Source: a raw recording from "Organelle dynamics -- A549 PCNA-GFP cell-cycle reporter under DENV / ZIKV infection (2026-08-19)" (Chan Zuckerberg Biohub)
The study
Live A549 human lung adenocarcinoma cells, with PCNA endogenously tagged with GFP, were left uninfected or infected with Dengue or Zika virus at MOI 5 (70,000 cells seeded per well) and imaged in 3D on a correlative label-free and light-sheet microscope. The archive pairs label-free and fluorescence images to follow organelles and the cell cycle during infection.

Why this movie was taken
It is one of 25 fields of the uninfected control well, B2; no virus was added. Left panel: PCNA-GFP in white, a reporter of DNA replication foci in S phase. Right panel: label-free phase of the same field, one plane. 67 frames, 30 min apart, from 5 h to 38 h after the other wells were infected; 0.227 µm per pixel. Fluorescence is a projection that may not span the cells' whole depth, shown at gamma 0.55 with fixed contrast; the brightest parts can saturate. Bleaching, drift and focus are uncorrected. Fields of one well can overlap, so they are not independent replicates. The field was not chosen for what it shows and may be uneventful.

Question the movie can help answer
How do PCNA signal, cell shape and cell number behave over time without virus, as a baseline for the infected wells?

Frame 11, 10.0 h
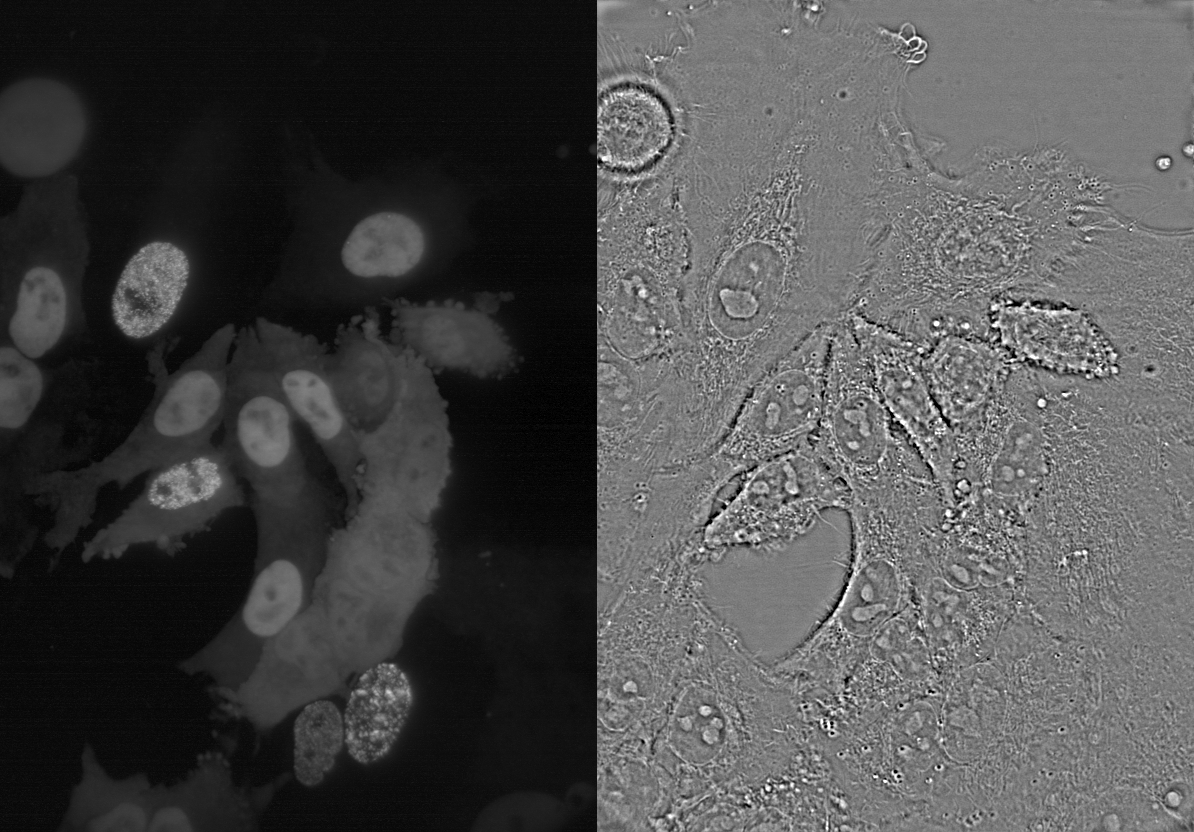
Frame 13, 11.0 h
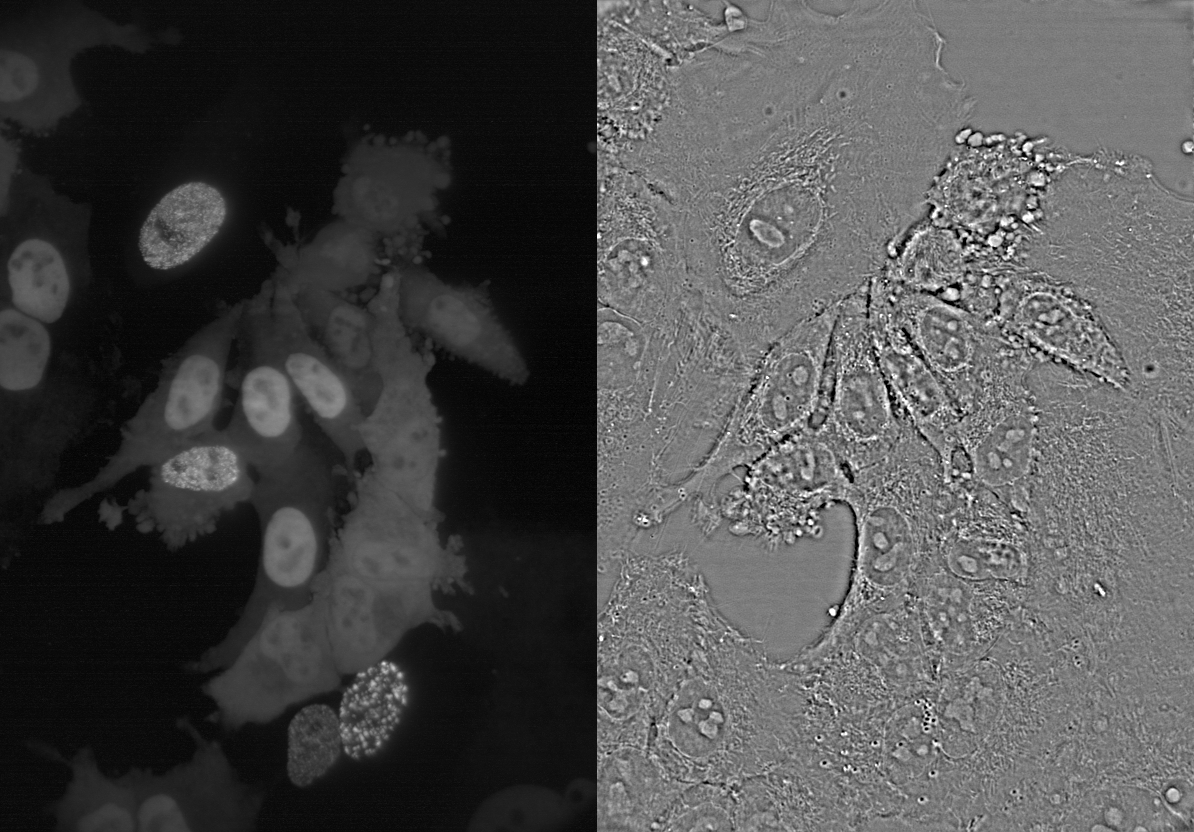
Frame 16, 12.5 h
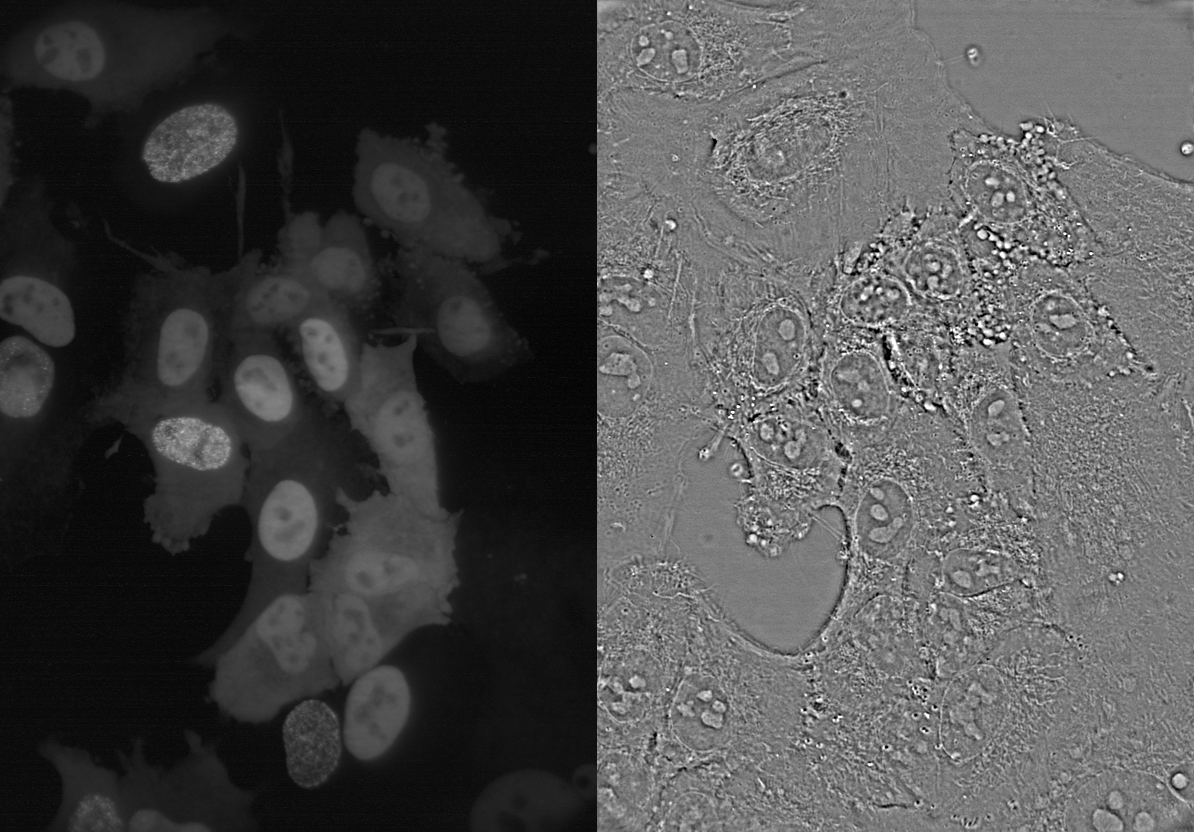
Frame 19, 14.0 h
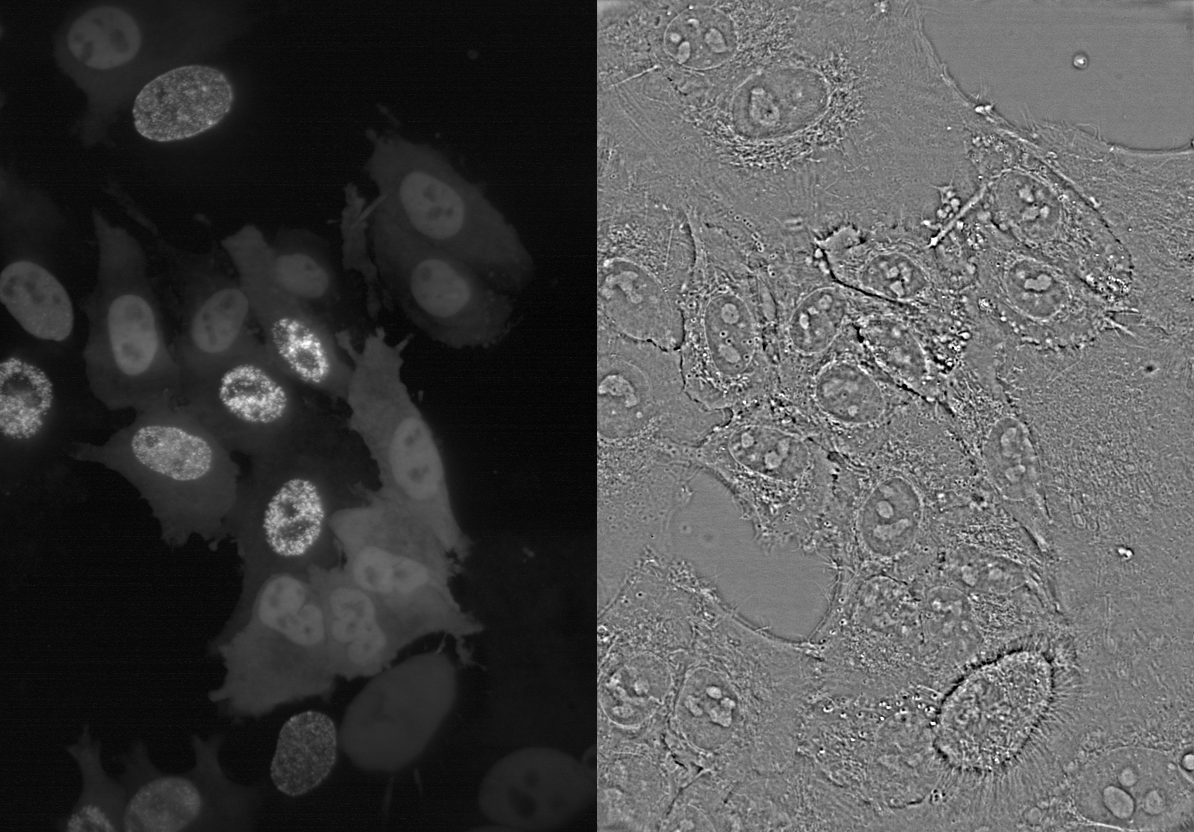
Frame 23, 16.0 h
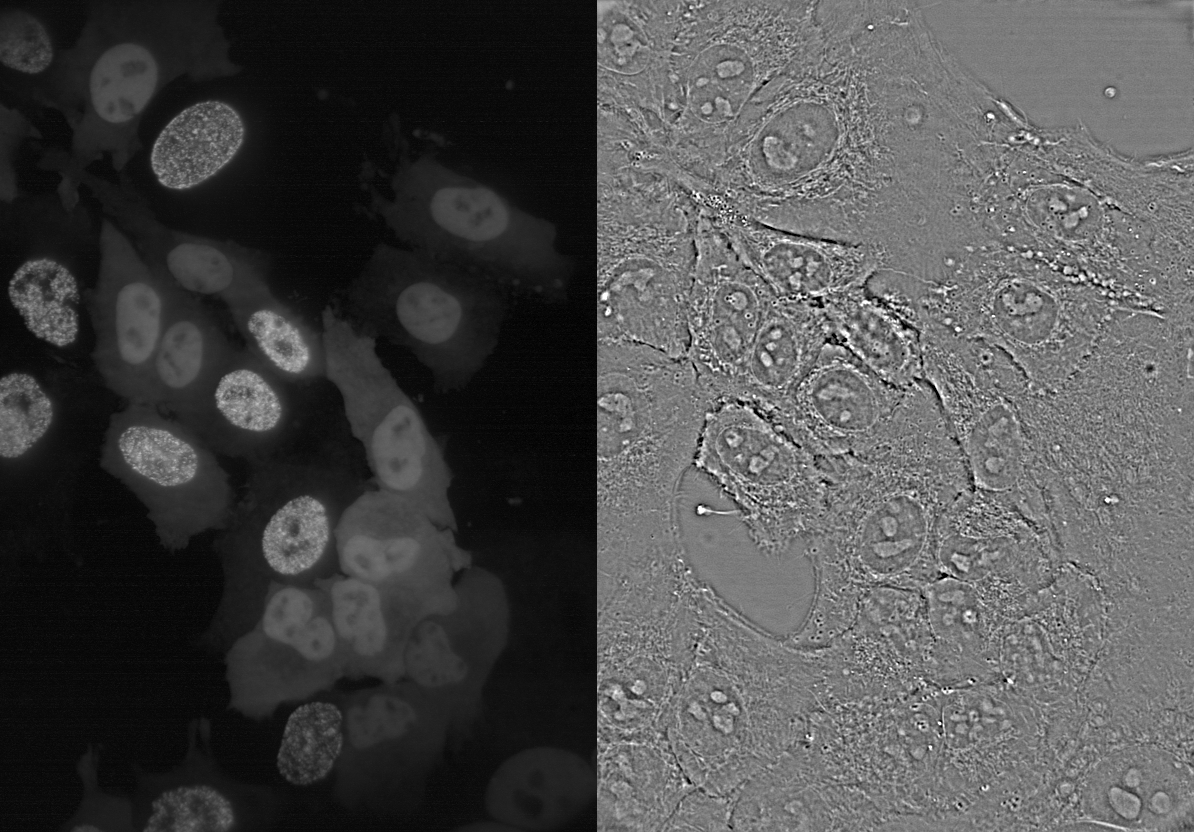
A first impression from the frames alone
Daughters that never re-entered S cluster in three neighbouring families. Of 15 daughters followed from birth by 22.5 h, four never formed foci. As I trace them, all four come from the three mothers at the upper free edge and border: both daughters of one edge cell, one of the other, and the one border daughter kept in view. All ten daughters from other families entered S. The non-cycling nuclei keep clear nucleoli and diffuse PCNA, and three of them dim over a day. Known biology: mother-cell stress and mitogen history can bias daughters toward quiescence. Inference: kinship, position at the edge or mother-cell history could set the choice. Three families are not independent, and some lineages were traced by position between 30-min frames.

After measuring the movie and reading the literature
Non-replicating daughter cells: real, but family clustering is chance-level
In an uninfected dish, four of fifteen newborn lung cancer cells did not start copying their DNA during about 28 hours of watching, but their falling into only three families is about what chance would give, and another newborn cell waited 26.5 hours before starting.

The tests that would decide the cause could not be run: there is no p21, phospho-Rb or Ki-67, and no view of the mothers before 5 h. The tests that could be run do not favour the family or edge reading of the non-entrants.

The observation itself is right. Of 15 A549 daughters followed from birth in this uninfected field, 4 show no replication foci to 38 h: both daughters of one free-edge mother, one of the second, and the one border daughter kept in view. The other 11 enter S. The border daughter drifts out at the top but stays diffuse in field 0134, directly above. A texture index stays below 0.09 in these four after 14 h, and reaches 0.17-0.41 in the four entering nuclei measured. The projection is unlikely to hide S phase, because neighbours show foci in the same frames. It could contribute to the dimming: only two of three nuclei fall steadily, the third falls after 33 h, and the single same-field control ends then.

"Never" means 27-28.5 h. The ten daughters from other families waited about 5 to 26.5 h, so a slightly shorter film adds a fifth non-entrant in another family. Drawing 4 of 15 at random gives a matched sister pair, hence three families or fewer, 38% of the time; using only the 11 daughters born by 11 h, 52%. At a 26 h horizon, sister status in main matches in 3 of 5 pairs against 2.3 expected (p=0.62). Against my reading, the four do all fall in the topmost three of eight families, a 1-in-56 arrangement noticed after the fact, or 4 in 56 for any side.

On position, a mother on the opposite rim of the same gap in 0134 had 2 of 2 daughters enter S. That is one counterexample, not a rate.

Sister waiting times do resemble each other by rank (main p=0.016; nine pairs elsewhere p=0.017), but this depends on the fastest families in main (p=0.20 without them), is inflated by shared censoring, and at an 8 h cut is absent in the other fields (p=1.0). An inherited component is plausible, not shown. Sister G1 correlation, split sisters, spontaneous quiescence in A549 and PCNA loss on exit are all published.

Nuclei without foci for more than 27 h occur in 3 of 4 other B2 fields, and 0043 holds a sister pair without foci for 33 h. The useful baseline: without virus, a daughter can go more than a day without S phase. The archive's lineage graph over all 25 fields would settle the family question.

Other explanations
1. Mother-inherited bias (p21, replication damage) makes E1's two daughters wait. For: rank resemblance of sister latencies; published in RPE1. Against: non-entrant pairing is at chance, E2 splits, mother history unmeasured. About 35% that it contributes; compatible with the main account and not exclusive.
2. Free-edge position sets the choice. For: the three mothers are topmost. Against: 0134 edge mother has 2 of 2 daughters in S, E2b enters, E1a moves inside and does not. About 7%.
3. Mistracking. For: 30-min gaps, crowding at 11-13 h. Against: both channels agree through frames 9-20 and E1/E2 nuclei are dimmer than their neighbours. About 5%.
4. S phase missed through projection or focus. Against: adjacent nuclei show foci in the same frames and S lasts many frames. About 3%.
5. Permanent arrest or senescence rather than a long G1. Not distinguishable in 28 h. About 15% for at least one cell.

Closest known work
Nearest: PMC11876327 (opened in part). A549 with endogenous mRuby-PCNA plus a CDK2 sensor; about 21% of A549 cells lower CDK2 after mitosis, p21-dependent (caption: 14/48, 20.8%; the printed fraction and percentage disagree). PCNA is lowest in G0/G1. Same line and kind of reporter; the passages read do not cover family grouping or edge position, which is all that is left as new here, and it did not hold up.
PMC5364389 (opened, keyword passages): RPE1 with endogenous PCNA and p21; sister G1 length R=0.53; mother S-phase damage leads to daughter arrest. Same family effect, other cells, with the marker missing here.
PMC5464964 (opened, passages): PCNA loss marks cell-cycle exit after serum starvation or contact inhibition (not in HeLa); 68% of sisters had distinct cyclin D1 kinetics and differed in G1 length. Covers dimming and split sisters; A549 not shown in the passages.
PMC8703172 (opened, passages): sisters making asynchronous quiescence decisions, 20-40% of 3T3 cells entering G0. Matches E2.
PMC6039982 (opened, passages): A549 pedigree correlations under a toxin; cell death, not S entry.
PMC7213986 (opened, passages): no sister or edge result in them.
PMC10359942 (abstract only): mother history biases daughters under glucose loss.

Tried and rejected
- Recovering the lost border sister: no left-hand neighbour field found, and a nucleus entering at the left later could not be linked.
- Bleaching as the whole cause of dimming: argued against by one control only (M1b), which stops being a control at 33.5 h, before the largest late drops.
- Large flat nucleus as dimming control: too dim (about 0.03), tracked only to 23.5 h.
- Drift and repeats: frame-to-frame shifts at most about 11 px, no repeated frame.
- 0127 in pair statistics: sisters leave the frame or I could not pair them safely; left out.
- A check entered one 0078 daughter as censored at 19.5 h; it shows foci at 38 h. Corrected in a check.
- My first draft said long-diffuse nuclei recur in 4 of 4 fields; at more than 27 h it is 3 of 4. It also overstated how steadily E2a dims.

